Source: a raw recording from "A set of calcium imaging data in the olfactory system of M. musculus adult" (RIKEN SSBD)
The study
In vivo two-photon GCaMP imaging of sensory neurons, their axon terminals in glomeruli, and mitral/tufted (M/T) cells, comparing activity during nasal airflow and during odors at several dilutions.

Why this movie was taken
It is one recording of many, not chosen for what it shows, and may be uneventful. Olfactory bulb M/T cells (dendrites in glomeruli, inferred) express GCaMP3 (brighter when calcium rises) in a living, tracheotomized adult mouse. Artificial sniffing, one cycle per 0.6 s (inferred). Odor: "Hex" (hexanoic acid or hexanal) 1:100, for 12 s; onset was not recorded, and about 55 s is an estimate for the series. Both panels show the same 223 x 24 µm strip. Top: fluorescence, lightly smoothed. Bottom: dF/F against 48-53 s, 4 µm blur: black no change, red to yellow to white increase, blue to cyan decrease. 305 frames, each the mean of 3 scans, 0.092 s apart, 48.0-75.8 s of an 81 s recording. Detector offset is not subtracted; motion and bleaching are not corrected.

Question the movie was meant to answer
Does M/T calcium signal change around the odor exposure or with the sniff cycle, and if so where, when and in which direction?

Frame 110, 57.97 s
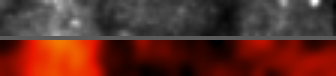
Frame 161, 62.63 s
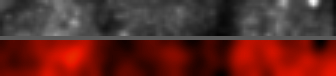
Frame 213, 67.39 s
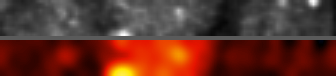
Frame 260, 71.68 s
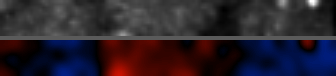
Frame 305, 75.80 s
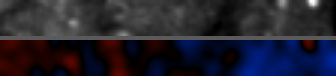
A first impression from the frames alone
The glomerulus least responsive at odor onset gives a patch-wide surge about 12 s later, when odor probably ends. Seen: middle M/T tufts gain only about 5% at onset, climb slowly from about 62 s, then surge from 67.0 s to about 66% at 68.3 s. By then the patch that responded first has adapted to near reference. The surge fills the patch up to both dark gaps and then reverses. Notes report similar timing in three repeats. Inference: this is an off-response, from rebound after lateral inhibition, sensory input that grows as concentration falls, or relief of receptor antagonism or depolarization block in the sensory axons. The last option is seldom considered and would also explain a weak response during strong odor. Valve times are unrecorded, so a delayed on-response is not excluded.

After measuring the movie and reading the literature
A nearly silent glomerulus lights up as odor ends
In the smell center of one living mouse brain, one patch of output-neuron branches barely reacts when a 12-second odor begins, creeps up during it, and then surges about 12 seconds later, when the odor should be ending, in all four recordings of the same spot.

Offset locking and mechanism are untested: the valve was not logged, duration and dilution never changed, and sensory axons were not imaged. What follows rests on 4 of 4 trials of one field.

Three patches of mitral/tufted dendrites lie in this strip, probably three glomeruli. The left one fires at once when odor arrives near 55.1 s and adapts; the right one stays up longer. The middle one does almost nothing at onset: its small rise is nearly matched by the dark gap beside it, so most is probably stray light. It then creeps up, breaks into a surge at 67.1-67.5 s, peaks near 68.2 s and has lost more than half its height by 71 s. A bright spot at its lower edge, perhaps a dendrite or cell body, does the same more strongly.

The surge is real. Traces correlate at 0.94-0.96 across trials. In main it exceeds twenty times the baseline noise, the strip moves by about half a micrometer, and the left patch falls meanwhile. Averaging and display scaling could not make it.

The interval from odor response to surge is 11.9-12.35 s, the stated exposure length, and the right patch dips at the same sniff in all four trials. I read this as a response to odor ending; a fixed-latency response is unlikely but not excluded.

Before odor, the patch's weak sniff ripple follows its neighbors and resembles the gap's in size. During odor and surge it has the opposite sign to the left patch, in 4 of 4 trials and beyond anything at other frequencies. Inhibition could do this, and so could weak input arriving half a cycle late.

Several measurements go against the tempting story that the neighbors hold this patch down. The left patch falls only after the surge has begun in 2 of 4 trials. Surge size ignores how far the neighbors fall. Once slow trends are removed, the ramp is not anticorrelated with the left patch. No dip below baseline is seen. Inhibition by unseen cells, and sensory neurons recovering as concentration falls, therefore remain about equally likely.

The kind of event is known. The nearest paper opened, PMC13066794, reports anticorrelated off-responses and rebound excitation in mouse mitral/tufted glomeruli; PMC3578271 proved offset locking in nearby cells by varying duration. PMC8059884 and PMC11908152 offer ready causes. What is left as new is a slow ramp and an opposite-phase ripple in one field. The source paper could not be read and may already plot these traces.

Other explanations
1. Sensory-neuron origin (relief of depolarization block or receptor inhibition, or a response that rises again as odor washes down through a preferred concentration). For: the right patch in trials 2-4 stays +28-31% at 67.6-69 s and nears baseline around 70-71 s, so odor may linger while the surge runs; the surge begins with, not after, the first sign of falling input; half-cycle-late ripple could be late weak input. Against: nothing direct; axons not imaged. 0.40. Falling concentration acting through circuit inhibition overlaps with the main explanation.
2. Delayed on-response with fixed 12 s latency. For: duration never varied, and the patch already climbs before 67 s. Against: abrupt kink at the nominal duration, at the same sniff as the right patch's dip, in 4 of 4 trials. 0.06.
3. Valve, pressure or airflow change at switch-off. For: valve unrecorded. Against: no comparable transient at onset, little airflow response of its own, and the surge lasts about 2.5 s. 0.03.
4. Motion, focus, light spill or bleaching. Against: drift about 0.5 um, left patch changes the opposite way, sharp limits at both gaps. Below 0.01.
5. Spontaneous burst. Against: same time in 4 of 4, trace correlations 0.94-0.96. Below 0.01.

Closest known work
Nearest: PMC13066794 (opened; 2026): two-photon calcium imaging of M/T glomerular dendrites in awake mice. Same: anticorrelated ON and OFF ensembles at odor offset; mentions rebound excitation of glomeruli after suppression during odor and suggests release of odor-evoked inhibition. Differs: awake, 1 or 5 s odors, population analysis. Left as new: only the slow ramp in a 12 s odor and the opposite-phase sniff ripple in one tracheotomized preparation, neither seen in the passages read.
PMC3578271 (opened): OFF juxtaglomerular cells; varying duration proved offset locking. Differs: single cells around glomeruli, not an M/T tuft.
PMC4219419 (opened): mitral cells occasionally show off-responses; none in nearly 1000 tufted cell-odor pairs. Differs: cell bodies.
PMC6397952 (opened): M/T cells that signal concentration decrements. Differs: spikes.
PMC8059884 (opened): slow facilitating glutamate responses (hexanoic acid is one example), recruited at high concentration in weakly responsive glomeruli; M/T suppression usually seen in glutamate too. Favors an input or presynaptic origin of the ramp; no offset surge in passages read.
PMC11908152 (opened): nearly half of M/T glomeruli rise then fall with concentration, modelled by inhibition. Would predict a surge as odor washes out; passages read do not describe offset.
PMC7335155 (opened): antagonism in sensory axons; mixtures, not offset.
PMC6597857 (opened): inhalation-linked suppression.
PMC3610170 (opened): apparent offset responses from sniff bursts in awake mice; unlikely here, as the sniff ripple keeps a steady 1.67 Hz.
PMC8127944 (opened) and PMC4585128 (opened, no match): nothing closer.

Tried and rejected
- Background light as cause of the surge: rejected; accepted as the cause of most of the onset response.
- Motion, saturation, repeated frames: rejected.
- My first reading that the left patch's decay drives the ramp: not supported after detrending.
- Hinge fits for odor end: inconsistent for the right patch in trials 2-4; the 7-frame mean biases the middle patch early. The sniff-template method was used instead.
- A delay versus sign inversion of the ripple cannot be told apart, since cross-correlation peaks near -3 and +3 frames alike.
- The spot is not sniff-locked above noise at baseline or early in odor on its own (about 1.1% and 0.5% against null ranges to 1.2%), and the spot threshold found no surge onset in trial 4.
- Processing: each frame is a mean of 3 scans and about 6.5 frames span a sniff, so averaging blurs but cannot create a 2.5 s surge or flip phase in one patch only. The panel is a 24 um strip of the glomerulus, so the whole glomerulus was not seen. The excerpt ends at 75.8 s. The dF/F reference (48-53 s) and lack of offset subtraction change size, not timing; the gray panel shows the same event.
- Ten searches found no paper with this exact trace.

